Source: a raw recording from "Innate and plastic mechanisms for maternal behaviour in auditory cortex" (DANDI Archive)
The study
Mouse pups away from the nest emit ultrasonic distress calls, and virgin females can learn to retrieve them while co-housed with a mother and litter. The authors image calcium in excitatory or inhibitory auditory cortex neurons of female mice during tones, recorded pup calls and calls morphed in tempo, asking how much sensitivity to calls is innate and how experience and oxytocin shape it.

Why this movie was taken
It is one of many recordings made to compare cortical responses before and during co-housing. This is the baseline session of a pup-naive virgin female (C57BL/6), imaged in vivo by two-photon microscopy. The single grey panel shows a calcium indicator (type not recorded) in excitatory neurons; a cell brightens as calcium rises with firing. Pup calls with changed inter-syllable intervals were played; the file label includes j1a, listed as a non-prototype call, but sound times are not stored. The clip lasts 59.14 s (232 frames, about 0.26 s apart), an excerpt from raw frames 544-777 of 2020, not chosen for its content. Running mean of 3 frames (0.8 s), 0.9 px smoothing, fixed contrast, gamma 0.85, enlarged 1.5-fold; no motion or bleaching correction, so image shifts can mimic brightness changes. Scale not recorded; the picture may be rotated or mirrored.

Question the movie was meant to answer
Do excitatory neurons in a naive female's auditory cortex change in brightness while tempo-morphed pup calls are played, and if so, which and when?

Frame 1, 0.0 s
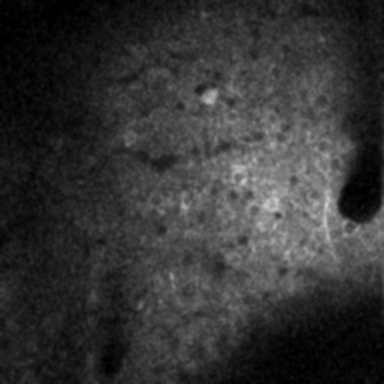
Excitatory neurons of the auditory cortex sit here in a dense felt of their own dendrites and axons, which gives the diffuse glow between cells. Several somata appear as rings around dark centres, because the calcium indicator fills the cytoplasm and is largely kept out of the nucleus. Smaller dark spots are probably unlabelled cells (inhibitory neurons, glia) or capillaries in cross-section. Blood vessels carry no indicator, so they appear as the dark branching channel through the tissue and probably the large void at its edge. A thin bright process near that void is likely a dendrite or axon.

When thalamic and local inputs drive these neurons to spike, voltage-gated channels admit calcium and the indicator brightens within a fraction of a second, then fades over roughly a second. In such cortex, responses are typically sparse, and local inhibition shapes their timing. The experiment asks whether a female without pup experience already has neurons tuned to call tempo.

At this moment most somata barely exceed the neuropil, consistent with low firing, while a few rings are brighter. One cell is filled throughout, perhaps from nuclear indicator in an overexpressing or unhealthy neuron. Brightness also reflects expression and depth, so one frame cannot establish activity.

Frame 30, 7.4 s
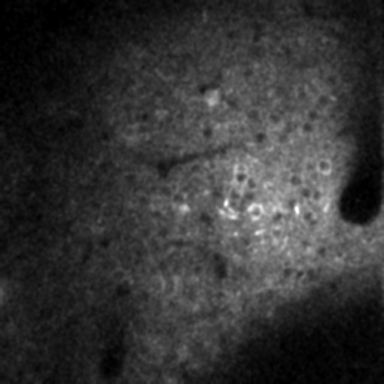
The solid-looking neuron probably fired a strong burst just after 5 s, and at least one neighbour followed within half a second. Until then activity stayed sparse. The thin process by the large void dimmed by 1.3 s, lit again from 2.6 s, was brightest at 3.1 s and was gone by 4.4 s, while nearby dark nuclei and a ring soma kept their appearance; brief calcium entry explains this better than focus. The solid-looking cell showed a rim around a darker centre at 4.9 s, during a small depth shift. By 5.1 s its signal above the neuropil had more than doubled, it peaked near 5.6 s at the display limit, and a thin curved neurite lit beside it until about 5.9 s. Two compact profiles among the central neurons appeared at 5.4 s and stayed bright to about 7 s; they may be dendrites of one active neuron cut in cross-section.

The soma was already dimming by 6.4 s, before the plane moved, as expected when calcium is cleared, and it is back near its starting brightness by 7.4 s. By then new rings and fragments appear and the vessel has changed outline, so these are not necessarily newly active cells. This dynamic response weakens my earlier suggestion of an unhealthy neuron with a filled nucleus. Without sound times, the burst cannot be tied to a call.

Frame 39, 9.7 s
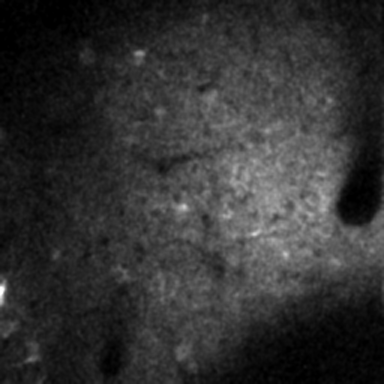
A small group of excitatory neurons and processes probably fired within about half a second of each other, while the plane sat away from its earlier depth. Two compact profiles below the central ring cells and a star-shaped cluster just above them lit between 7.4 and 7.9 s, stayed bright to about 8.7 s and had nearly faded by 9.7 s. A neighbouring elongated ring stayed recognisable while they dimmed from 8.7 to 9.2 s, so calcium clearance is a better explanation than focus alone. Their shared timing, and a thin tail on one, support the idea that they are branches of one neuron.

Near the lower vessel, a ring-shaped soma appeared at 7.7 s, was brightest at 8.2-8.4 s together with a thin neurite, and then declined. Spikes opening calcium channels in both would explain this, though the whole cell passing through focus remains possible. At the tissue's far edge another structure brightened from about 8.2 s and persists.

The crisp rings and dark nuclei of 7.4 s have largely blurred away, and the dark vessels have changed outline, so their loss mainly reflects a new plane rather than silenced neurons. The near-simultaneous onsets could reflect shared input, but only a few structures join in and no population-wide response appears.

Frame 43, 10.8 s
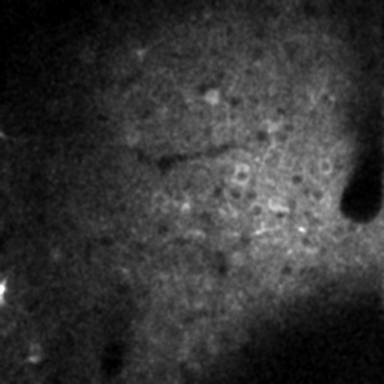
Most of the tissue is probably just settling back into a plane that cuts through cell bodies, with little new firing. The central ring soma re-emerges by 10.0 s, a second ring beside the large void by 10.5 s, and between them many dark nuclei sharpen while the thin vessel lengthens. Calcium cannot redraw vessels or create nuclei, so this return supports the earlier view that the rings were lost to focus, not silenced. Some dark spots now have faint rims, so they may be nuclei of quiet labelled neurons rather than unlabelled cells, as I first suggested.

The solid-looking cell beside the short upper vessel returns to its starting brightness over the same second, which also looks like refocusing. A small body on the upper flank was bright from 9.5 to 10.5 s and faint by 10.8 s, and a compact profile, perhaps a dendrite in cross-section, appears at 10.0 s, is bright by 10.2 s and persists. Both changed along with the plane, so firing remains unproven. The soma near the lower vessel had lost most of its signal by 10.0 s, and that decline began while the plane was still displaced, which favours calcium clearance over simple passage through focus. By 10.8 s a neuron above the vessel begins to show a fine descending process.

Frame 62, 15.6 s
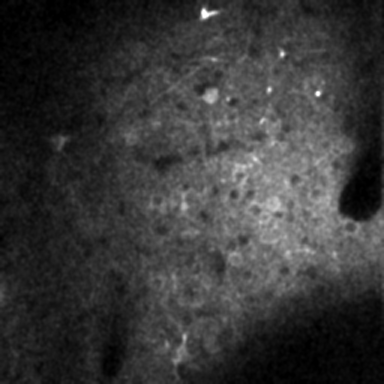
Several excitatory neurons probably fired here while the plane stayed stable, first singly and then as a small group. The neuron above the vessel lit a forked, descending process at 11.0-11.3 s and faded by 12 s. A soma beside the thin vessel then lit at 11.8-12.5 s with a neurite and was gone by 13.3 s, when a compact profile left of the central ring peaked before dimming by 14.1 s. The central ring and nearby dark nuclei stayed recognisable, favouring brief calcium entry over focus change.

Near the lower tissue edge, a branched neuron emerged from 13.3 s, was brightest at 14.8 s and had partly faded by 15.6 s. Its soma and dendrites brightened together, as expected if spikes spread back into the dendrites.

From about 15 s a soma at the upper tissue edge became one of the brightest objects in the field, and by 15.6 s scattered compact profiles and long thin processes had lit in the upper tissue, perhaps dendrites of one or a few active neurons. The vessel looks slightly patchier, but the central rings and nuclei are unchanged, so a plane shift explains this group poorly. Their onsets within about half a second suggest shared input or shared parent cells.

The solid-looking cell has stayed at its starting brightness since 10.8 s, so its return then was refocusing.

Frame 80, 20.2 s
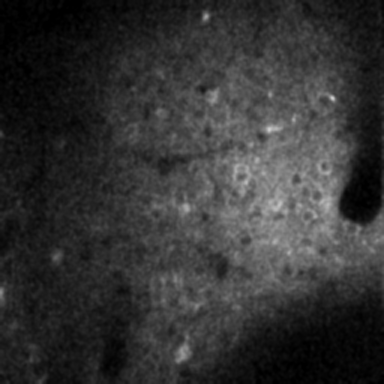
Several neurons that fired around 15-16 s are probably clearing their calcium, and only later does movement through the plane take over. The isolated soma at the dim flank rose from 15.6 s to a peak near 16.1 s with a descending process, then declined over about 3 s. The soma at the upper tissue edge stayed bright to about 17.7 s before fading, and the upper compact profiles held until 17.2-18 s. All brightened while the central rings and nuclei were stable, which favours firing, although the final loss of the profiles overlaps the shift.

From about 17.7 to 19.2 s the plane moves. The filled soma among the central neurons opens into a ring around a dark nucleus at 18.7 s, just as the central ring blurs; by 20.2 s the central ring is sharp again, another ring has emerged beside the large void, and the first soma has become indistinct. This opposite behaviour fits sections at different heights through neurons at different depths. The solid-looking cell also shows a darker centre at 18.7 s, as it did near 5 s, so it probably excludes indicator from its nucleus.

The branched neuron at the lower edge flares again from 17.7 s, more brightly than before. A similar plane at 4.9 s did not show it, so renewed firing is likely. No population-wide response appears.

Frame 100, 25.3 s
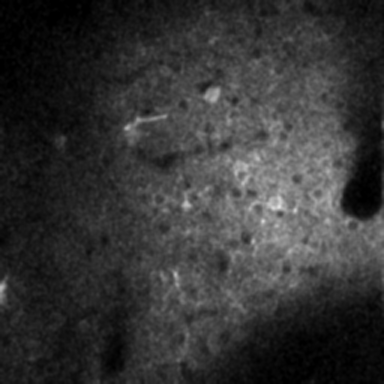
A few excitatory neurons probably fired separately here, amid another excursion through focus. At 20.5-22.0 s the central ring blurs and new thin processes cross the tissue, so those processes were mostly brought into the plane. One candidate for firing is a soma next to the large void: its ring is bright at 22.0 s and still clear at 22.8 s, after the central ring has sharpened again, then fades to the faint rim it had at 20.2 s. That decay fits calcium being cleared after spikes.

On the dim flank, a soma and its descending process brighten at 22.8 s and fade within about 2 s. By 25.3 s a branched process flares beside the thin vessel, absent at 24.6 s while nearby landmarks change little. A very similar plane at 12-13 s showed nothing there, so calcium entry into a dendrite is the better explanation.

Sharper nuclei and two brighter filled somata from 24.6 s look like refocusing. The solid-looking cell is back at its usual brightness without a clear dark nucleus; its darker centre has shown most clearly when the plane shifted near 5 and 18.7 s, so the usual section probably misses most of the nucleus.

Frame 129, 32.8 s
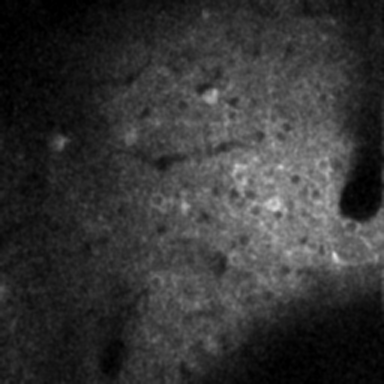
A small group of excitatory neurons probably fired almost together here, followed by others one at a time, and the steadier plane makes this the clearest evidence so far. The branched process beside the thin vessel was brightest at 25.6-26.4 s and vanished by 27.9 s, leaving a faint soma-like body at its base. This strengthens the case for calcium entering a dendrite and being cleared. Two compact profiles below the central rings lit at 25.6-25.9 s, within about half a second of that process, and had nearly faded by 28.2 s; shared timing suggests dendrites of one neuron, though co-active cells would look alike. The soma beside the vessel that fired near 12 s brightened again from 26.1 s, peaking near 27.4 s.

A soma near the lower tissue edge rose from 26.9 s, peaked near 28.7 s and then declined over a few seconds. A curved process below the large void flared at 28.7-29.2 s, faded to a bright spot at its bend, and flared again more weakly near 32.5 s, as the dim-flank soma brightened too.

The central rings, dark nuclei and vessel stayed recognisable throughout, so focus alone explains these selective transients poorly. The activity is sparse and partly grouped, either spontaneous or call-driven; without sound times these cannot be separated.

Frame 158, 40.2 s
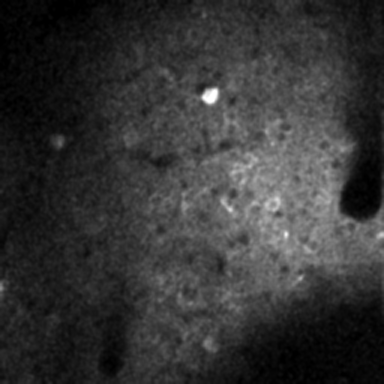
The solid-looking neuron probably fired another strong burst here, as clear as the one near 5 s and in a steadier plane. It stayed steady until 37.4 s, then from 37.6 s rose to the display limit by 38.1 s, so its signal above the neuropil at least doubled, together with a thin curved process like the earlier one, while the central rings, dark nuclei and vessel kept their appearance. By 40.2 s the process had vanished but the soma remained bright. Thin neurites have more membrane per volume and generally clear calcium faster, though a small shift could also hide the process. This repeated response argues against a merely overexpressing, unresponsive cell.

Just before, the dim-flank soma and the soma near the lower tissue edge rose together from about 36.6 s, peaked near 37.5 s and had dimmed by 38.9 s. They may share input, but one coincidence cannot show it.

An elongated process below the central nuclei and two compact profiles toward the lower edge lit together at 34.1 s, faded by 35.5 s and lit together again at 40.2 s. The plane was steady at 34.1 s, and very similar sections at 29.4-29.7 s and near 39 s lacked them. Shared calcium entry, perhaps in branches of one neuron, fits better than a recurring plane.

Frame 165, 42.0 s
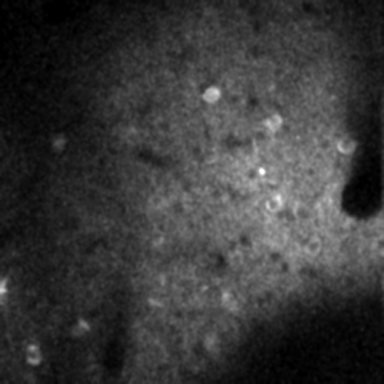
The solid-looking neuron is probably clearing the calcium from its burst. It dims steadily from 40.2 s to 42.0 s, starting while the central rings and dark nuclei were still stable, so the early decay supports real firing. From 40.7 s to 41.7 s its rim stands out around a slightly darker centre, which again favours a nucleus that largely excludes indicator.

The elongated process and the two compact profiles toward the lower edge fade together by 41.0 s. That is expected if they belong to one neuron clearing calcium, although the plane begins to move over the same time. Much of the rest is probably a new plane: a soma above the central ring and a ring beside the large void emerge from 41.5 s, as the vessel changes outline.

On the dim lower flank, a two-lobed soma is bright by 41.5 s and persists. A compact profile, perhaps a dendrite in cross-section, appears between the upper soma and central ring at 41.7 s and is brighter at 42.0 s. Both could reflect firing, but the coincident shift leaves this unproven.

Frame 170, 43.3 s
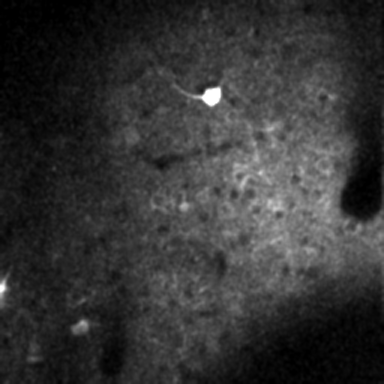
The solid-looking neuron probably fired again, about five seconds after its previous burst began. Its soma was still dim at 42.5 s, opened into a rim around a darker centre at 42.8 s, brightened at 43.0 s and was at the display limit by 43.3 s, with a curved neurite lighting alongside it, as in its earlier bursts. The plane was shifting, but most of that shift was over by 43.0 s, when the vessel had already lengthened and dark nuclei had sharpened, so focus alone poorly explains the final jump. Spikes opening calcium channels in soma and neurite fit better. The dark centre again supports an indicator-poor nucleus.

Elsewhere, refocusing probably dominates: the central ring and the ring by the large void blur out, and the upper soma gives way to a short process, as if the section moved from cell body to dendrite. The compact profile stretches and fades as they do, but a roughly similar plane at 18.7 s lacked it, so brief firing remains possible. On the dim flank, another soma brightens steeply from 41.7 s to a peak near 42.7 s; comparable planes near 5 and 18.9 s showed almost nothing there, which favours firing. No population-wide response appears.

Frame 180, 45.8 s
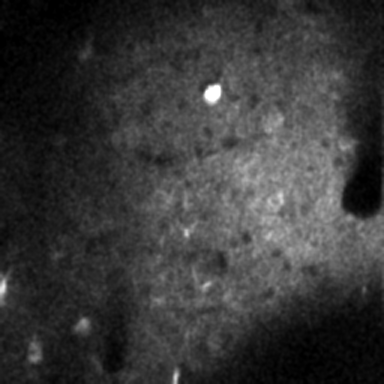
The solid-looking neuron probably still carries a heavy calcium load from its latest burst. Its soma stays at the display limit throughout, which could hide early decay or further spikes, so its filled look here says nothing about nuclear exclusion. Its curved neurite is brightest at 43.8 s, with finer branches faintly visible below the soma, then dims from 44.0 s and is gone by 45.1 s. Faster calcium clearance in a thin process may contribute, but the fade overlaps a depth shift that peaks near 44.0 s and another from 44.5 s, and the soma's rounder outline fits a section above or below the neurite's exit.

Refocusing probably explains the central neurons: their rings and dark nuclei return by 43.8 s, then blur as the upper soma reappears and a lower ring sharpens by 45.3 s.

A small forked profile, probably a dendrite, peaks near 45.3 s. By 45.8 s a process at the lower tissue edge and two dim-flank somata are brighter; firing is possible, but the shift leaves it unproven.

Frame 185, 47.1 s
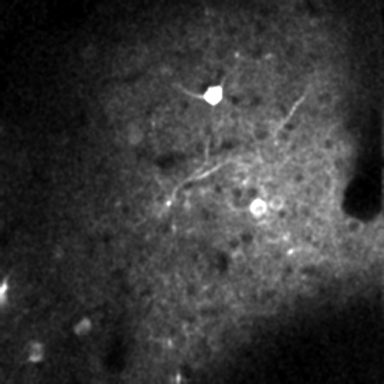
The solid-looking neuron is probably still firing, or holding an unusually large calcium load. Its soma stays at the display limit nearly four seconds after its latest burst began, whereas the burst near 38 s was dimming within about two. From 46.9 s a neurite reappears at one corner, almost as bright as at 43.8 s, and the soma turns angular where processes leave it. The plane is moving again, so this neurite's earlier loss may have been focus more than fast clearance, but its brightness now suggests calcium is still high.

Among the central neurons, a ring soma absent at 46.3 s is bright by 46.6 s and brighter by 47.1 s, while the adjoining ring changes little. Spiking probably adds to the brightening, but dark nuclei sharpen and the upper soma gives way to a straight, beaded process, so refocusing contributes.

Long processes along the vessel emerge from 46.1 s and intensify. One branch runs toward the solid-looking neuron and may be its dendrite, which would explain its brightness, though continuity is unproven. Two dim-flank somata brighten together to a peak near 46.5 s and are dimming by 47.1 s; both also brightened during the shift at 42 s, so firing and focus are hard to separate. With the central ring, several structures peak within about a second, but most somata in the field do not join.

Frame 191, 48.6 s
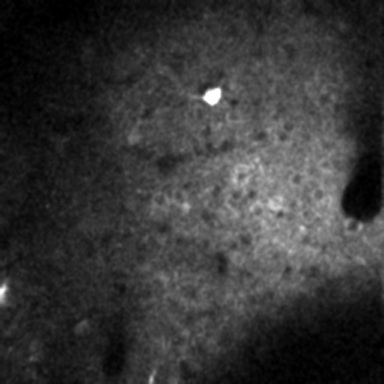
The neurons that lit around 46-47 s are probably clearing their calcium as the tissue settles back toward its usual depth. The ring soma that flared among the central neurons dims from about 47.6 s, is a thin crescent around its nucleus by 47.9 s, and is barely above the neuropil by 48.6 s. Two dark nuclei beside it stay recognisable, and most of its decline comes after the plane has steadied, so calcium clearance after a brief burst probably contributes; the adjoining ring closes into a diffuse patch, as expected if the section moves off its nucleus.

The processes along the vessel and the straight, beaded process fade together by about 48.1 s, while another ring opens around a dark nucleus above the central cells. This joint loss during the return favours focus over simultaneous clearance in separate dendrites, though they could share one active parent. As one compact profile fades, another appears nearby at 47.6 s and dims by 48.6 s, possibly one slanting dendrite cut at successive depths.

The solid-looking neuron remains at the display limit over five seconds after its latest burst began, consistent with continued firing or slow calcium clearance, although its neurite largely drops out. The dim-flank somata lose more than half their signal, from either cause.

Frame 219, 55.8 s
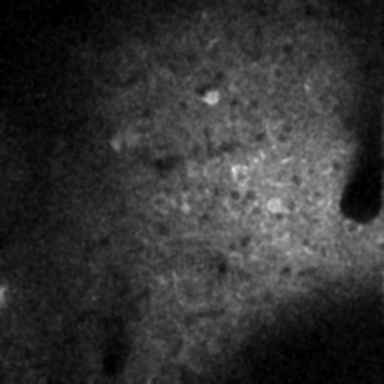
The solid-looking neuron is probably shedding its calcium load at last. Its soma drops below the display limit by 49.4 s, regains it partly by 50.2-50.4 s, holds to about 52.2 s and then declines through 55.8 s. The dip falls exactly on a depth excursion, and this soma also dimmed when the plane moved near 8-10 s and 20.5-23 s, so the recovery is probably mostly refocusing; a further burst that prolonged the plateau remains possible. The slow fall after 52.5 s, with vessel and nuclei recognisable, fits clearance.

Other neurites probably carried brief calcium signals. At 50.2-50.9 s a compact profile left of the central cells flares, having nearly faded by 52.2 s. The elongated process beside two dark nuclei peaks with it, and the two profiles toward the lower edge brighten within about half a second, the same set that lit together at 34.1 and 40.2 s. Near the upper end of the large void, a thin process with a bright swelling lights by 53.5 s, stays bright to 54.5 s and is almost gone by 55.8 s. The vessel changes much less, favouring a local calcium transient over focus alone.

By 55.8 s short processes sharpen around the central ring, as calcium entry or a small plane shift. Activity remains sparse, with small groups recurring.

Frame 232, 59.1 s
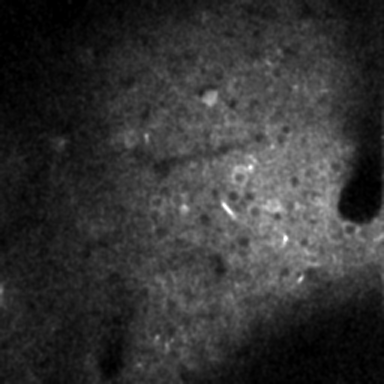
Dendrites of one or a few excitatory neurons probably fired in two successive groups. Four short profiles around the central ring, faint at 55.8 s, flared together by 56.3 s, stayed bright at 56.8 s and had mostly faded by 57.6 s. Their shared timing suggests branches of one neuron, perhaps invaded by its spikes or by a dendritic spike. Their sharpening at 55.8 s now looks more like the start of calcium entry; the vessel lengthened at onset, so refocusing may contribute, but similar planes at 13 s and 49 s did not show them.

A compact profile near the vessel's left end then lit by 57.3 s and had nearly faded by 59.1 s. From 57.9 s the elongated process below the central nuclei and the two profiles toward the lower tissue edge brightened together for at least the fourth time, after 34.1, 40.2 and 50.7 s, and more strongly than before. The nuclei held steady, favouring a calcium transient, and the repeated co-activation makes one parent neuron more likely.

The solid-looking neuron brightened briefly to about 1.5 times its resting signal at 57.9-58.1 s and was back at its starting level by 59.1 s, probably a much smaller burst than its earlier ones. Activity remains sparse to the end, and without sound times none of it can be assigned to pup calls.

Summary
Excitatory cortical neurons admit calcium through voltage-gated channels when they spike, then clear it, so the indicator brightens briefly. In this naive female, activity looked sparse, with single cells and small co-active groups but no population-wide response. Sparse firing is also known from awake rat auditory cortex, where a sound typically drives strong firing in under 5% of neurons at any instant [PMC2214813]. The clearest groups began at 7.4-7.9 s (a soma with neurite near the lower vessel, a star-shaped cluster and two profiles), 15.1-15.6 s (a soma at the upper tissue edge and scattered upper profiles), 25.3-25.9 s (a branched process and two compact profiles) and 55.8-56.3 s (four profiles around the central ring).

The solid-looking neuron gave the strongest signal. It burst at 5.1 s with a curved neurite and decayed within about two seconds, burst again at 37.6-38.1 s and was dimming by 42.0 s, then rose at 43.0 s and stayed at the display limit for about six seconds. After a dip near 49.7 s, probably defocus, it declined from 52.5 s, rose briefly at 57.9 s and ended near its starting brightness. At its peaks its signal above the neuropil at least doubled; the display limit hides the true size.

The tissue also moved through focus, redrawing vessels and nuclei, mainly at 7-10, 18-19, 20-24, 41.5-42.8, 43.6-47 and 49-50 s. Some apparent gains or losses of cells therefore reflect depth rather than firing.

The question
The movie answers this partly. Some excitatory neurons and processes almost certainly change calcium during the recording. The clearest is the solid-looking neuron, at 5.1, 37.6-38.1 and 43.0 s, the second while neighbouring rings, nuclei and vessel held steady. The transients at 15.1-16.1, 25.3-29.2, 34.1, 36.6-37.6 and 53.5 s also began in a stable plane. Those at 7.4-9 and 56-58.6 s are supported because similar planes at other times lacked them. Many changes at 20-24 and 41.5-48.6 s remain confounded by focus. Whether calls caused any of these changes cannot be answered: sound times are missing, the excerpt has no known silent period, onsets showed no regular rhythm beyond chance, and spontaneous firing would look the same. Tempo preference and innate sensitivity therefore remain untested here.

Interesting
1. The solid-looking neuron held a high signal far longer than its neighbours in the 43 s burst, yet cleared within about two seconds after the one at 5 s. That difference argues against slow clearance or indicator buffering as the whole explanation and points to sustained or repeated firing. In another baseline recording of this field in the same animal, the cell and its neurite also brightened and faded, and a dark nucleus was clear in one plane, so it is probably not simply an unhealthy filled cell. In other work, prolonged bursts to a trained sound were largely absent from untrained mice [PMC7459331], so whether this burst is sound-driven would be worth knowing. I am confident in the response, but not its cause. Cell-attached recording with sound times would test it.

2. An elongated process and two profiles toward the lower edge lit together at 34.1, 40.2, 50.7 and 58 s, with brightness traces correlating at 0.85-0.89, although the section through their neighbours differed. They are probably dendrites of one neuron, or tightly co-active cells; a recurring plane is less likely, because similar sections at other times lacked them. The star-shaped cluster and its two profiles of 7.4-9 s also lit together again in the other recording. Confidence is moderate. Volumetric imaging and single-cell tracing would decide.

3. Processes sometimes flare without an obvious active soma (25.3, 53.5, 56.3 s). These may be local dendritic spikes, or branches of neurons outside the plane. Confidence is low. Simultaneous soma and dendrite imaging with a calcium-insensitive second fluorophore would separate these from focus changes.

